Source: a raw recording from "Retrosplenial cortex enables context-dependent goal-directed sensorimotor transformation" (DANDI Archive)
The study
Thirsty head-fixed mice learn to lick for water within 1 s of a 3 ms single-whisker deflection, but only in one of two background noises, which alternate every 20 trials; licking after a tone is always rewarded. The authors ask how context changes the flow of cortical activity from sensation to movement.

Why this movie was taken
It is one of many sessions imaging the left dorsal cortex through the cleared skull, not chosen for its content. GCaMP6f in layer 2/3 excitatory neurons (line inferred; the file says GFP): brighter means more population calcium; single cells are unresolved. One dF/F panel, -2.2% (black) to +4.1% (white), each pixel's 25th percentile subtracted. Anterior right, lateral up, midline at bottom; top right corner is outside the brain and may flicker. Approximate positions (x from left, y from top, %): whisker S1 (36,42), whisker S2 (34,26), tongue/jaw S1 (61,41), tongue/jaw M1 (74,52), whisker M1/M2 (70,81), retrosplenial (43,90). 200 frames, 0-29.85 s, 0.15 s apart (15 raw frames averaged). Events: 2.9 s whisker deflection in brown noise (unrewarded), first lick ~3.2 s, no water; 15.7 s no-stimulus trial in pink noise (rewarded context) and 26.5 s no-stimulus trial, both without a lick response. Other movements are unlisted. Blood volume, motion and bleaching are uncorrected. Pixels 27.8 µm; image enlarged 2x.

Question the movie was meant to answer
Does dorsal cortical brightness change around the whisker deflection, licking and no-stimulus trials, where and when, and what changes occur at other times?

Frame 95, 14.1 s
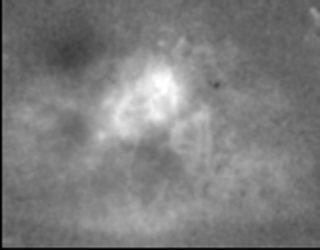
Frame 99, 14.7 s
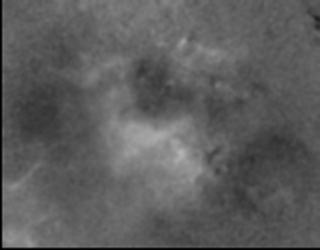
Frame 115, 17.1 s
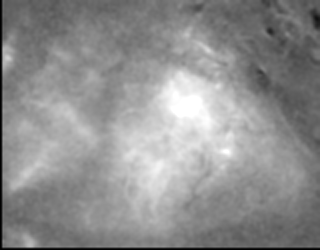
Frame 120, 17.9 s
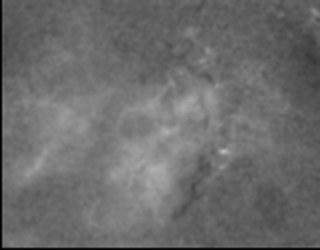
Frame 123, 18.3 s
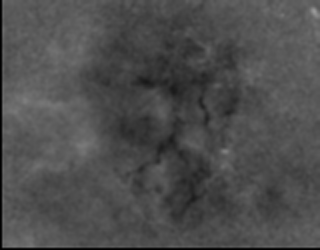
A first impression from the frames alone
A broad, vessel-free posterior dip opposes face-cortex activation and reverses within a second. At 16.2 s a large soft-edged posterior region is dark while snout cortex is raised. No dark arterial tree outlines it and no local flare precedes it, and by 17.0 s a raised patch occupies part of it. A smaller posterior dark area accompanies bright face cortex at 28.1 s and refills by 28.9 s. The opposite pairing appears at 2.1-2.5 s, when posterior cortex is bright and orofacial cortex dark. Haemoglobin dimming elsewhere in the movie is vessel-first, so I infer that reduced posterior firing during face engagement is plausible. The two clearest dips follow the no-stimulus trials by about 0.5 and 1.5 s, which is probably coincidence.

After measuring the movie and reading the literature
Back of cortex dims briefly on its own
In calcium movies of three mice, a patch at the back of the cortex sometimes dims for about a second while the face area is bright; the dimming is probably, though not provably, a real drop in local nerve-cell activity, and in all six movies checked the two areas on the whole rise and fall together and do not oppose each other.

No haemodynamic channel, spikes or face video came with these clips, so the cause of the dip remains inferred. The proposed opposition to face cortex came out negative in 6 of 6 movies.

What is seen: a large patch at the back of the left cortex goes dark at about 16 s. It falls from +0.40% to -1.26% in 0.45 s, regains 0.73% in the next 0.15 s, and is below baseline for about 0.9 s. It is soft-edged, about 2.7 mm2, and separate from a snout patch that brightens at the same time. A patch outside the brain stays flat. The 28 s dip is visible but shallow.

Could processing have made it? Averaging 15 frames and subtracting a fixed value per pixel cannot create a fast local fall; the subtraction only sets which level counts as dark. Clipping of black in deep troughs slightly distorts correlations. Excerpting matters more: each clip is 30 s of a long session, and these frames were picked because they look opposed.

Is it neural? Vessel texture cannot settle it, since vessel templates match each other only weakly. The GFP control helps. There, fast posterior changes mostly follow the rest of cortex (R2 0.83 in low-movement frames), with no unexplained fall above 0.9%. In 5 of 5 GCaMP clips the rest predicts only 19-47%, and such falls do occur. The fast posterior signal is a compact disc in the three GCaMP mice and broad and vessel-lined in GFP. Against this reading, a simple detector finds two dips in GFP, GFP fluctuates less overall, and there is one GFP clip. I put a local calcium decrease at about 70% and blood at 20%.

Does it oppose face cortex? Correlations are positive in 6 of 6 movies (0.37-0.74). When posterior is low, face is below its average in 6 of 6. Opposed fast changes are fewer than the chance mean in 6 of 6. The mirror case at 2.1-2.5 s is face dimming on a branching vessel, probably blood. The 17 s refill belongs to a cortex-wide brightening during movement. The striking frames are best read as coincidences between partly independent modules.

The source paper uses no visual or parietal seed in the passages read and reports no such dips there. The nearest known result is cue-locked suppression of posterior association cortex in comparable layer 2/3 mice (PMC7142160). What remains new is only the description of single spontaneous dips in three mice, so interest is low.

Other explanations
(1) Haemodynamic absorption, capillary or vein without visible arteries: 20%. For: uncorrected 488/525 nm imaging; GFP focal dips of -0.63 and -0.80% posterior; clip troughs in the same ROI reach -1.56% during apparently haemodynamic dimming (frame 165); in same-mouse rec_16214553 several dips follow strong posterior flares by 0.5-1 s. Against: GFP dimming is broad or vessel-led and 0 of 198 windows show a local residual above 0.9%. (2) Reciprocal suppression of posterior by face engagement: about 6%. For: simultaneous maps at 108-109 and 188, and RD056 frames 49-52. Against: positive correlation and opposed events below the chance mean in 6 of 6; partial correlation near zero (-0.07 to 0.23). (3) Motion, stray light or scaling: under 3%; off-brain patch flat and no vessel-edge ghosts at 107-112, in contrast to 114-115. (4) Response to the no-stimulus trial: two events in one clip, not testable; similar dips occur at other times.

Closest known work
Nearest: PMC7142160 (opened in passages): layer 2/3 GCaMP6f widefield imaging in a whisker task; posterior association areas PM and RD (and RL before learning) are suppressed between cue and touch. Same: posterior reduction in this kind of signal. Differs: trial-averaged, cue-locked, learning-related. What is left as new: single, spontaneous, roughly one-second posterior dips, a descriptive addition only. PMC5883328 (opened): voltage imaging; arousal depolarises then hyperpolarises V1 and auditory cortex, and only hyperpolarises LM and barrel cortex. Differs: locomotion/pupil over seconds, voltage. PMC8285666 (opened in passages): same laboratory; reduction in orofacial cortex after a whisker stimulus with spike confirmation, and negative intrinsic signals in visual cortex about 1 s after a visual stimulus. Differs: place and trigger. PMC12119086 (opened in passages): GFP signals from haemodynamic occlusion can match sensor signals in size and vary by region; it supports the main rival.

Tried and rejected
Opposition by raw, high-passed and partial correlation and lagged cross-correlation: positive or near zero at zero lag; modest negative values (to about -0.34) at 1-2 s lags in some movies, as fluctuating signals can give. Opposed-event counts against circular shifts: below the chance mean. Vessel index as high-pass SD over mean drop: rejected, since it is just as low (0.06) in the 24.5 s dimming that does show vessels; replaced by template matching, also weak. Threshold dip detector: fires twice in GFP (8.9 s movement frame; 25.4 s), so not calcium-specific; replaced by regression on other regions. Movement index: no flags in RD056, so its 'no-move' row is unfiltered. Not run: alignment of dips to whisking or jaw video, haemodynamic regression, spikes (no data supplied).

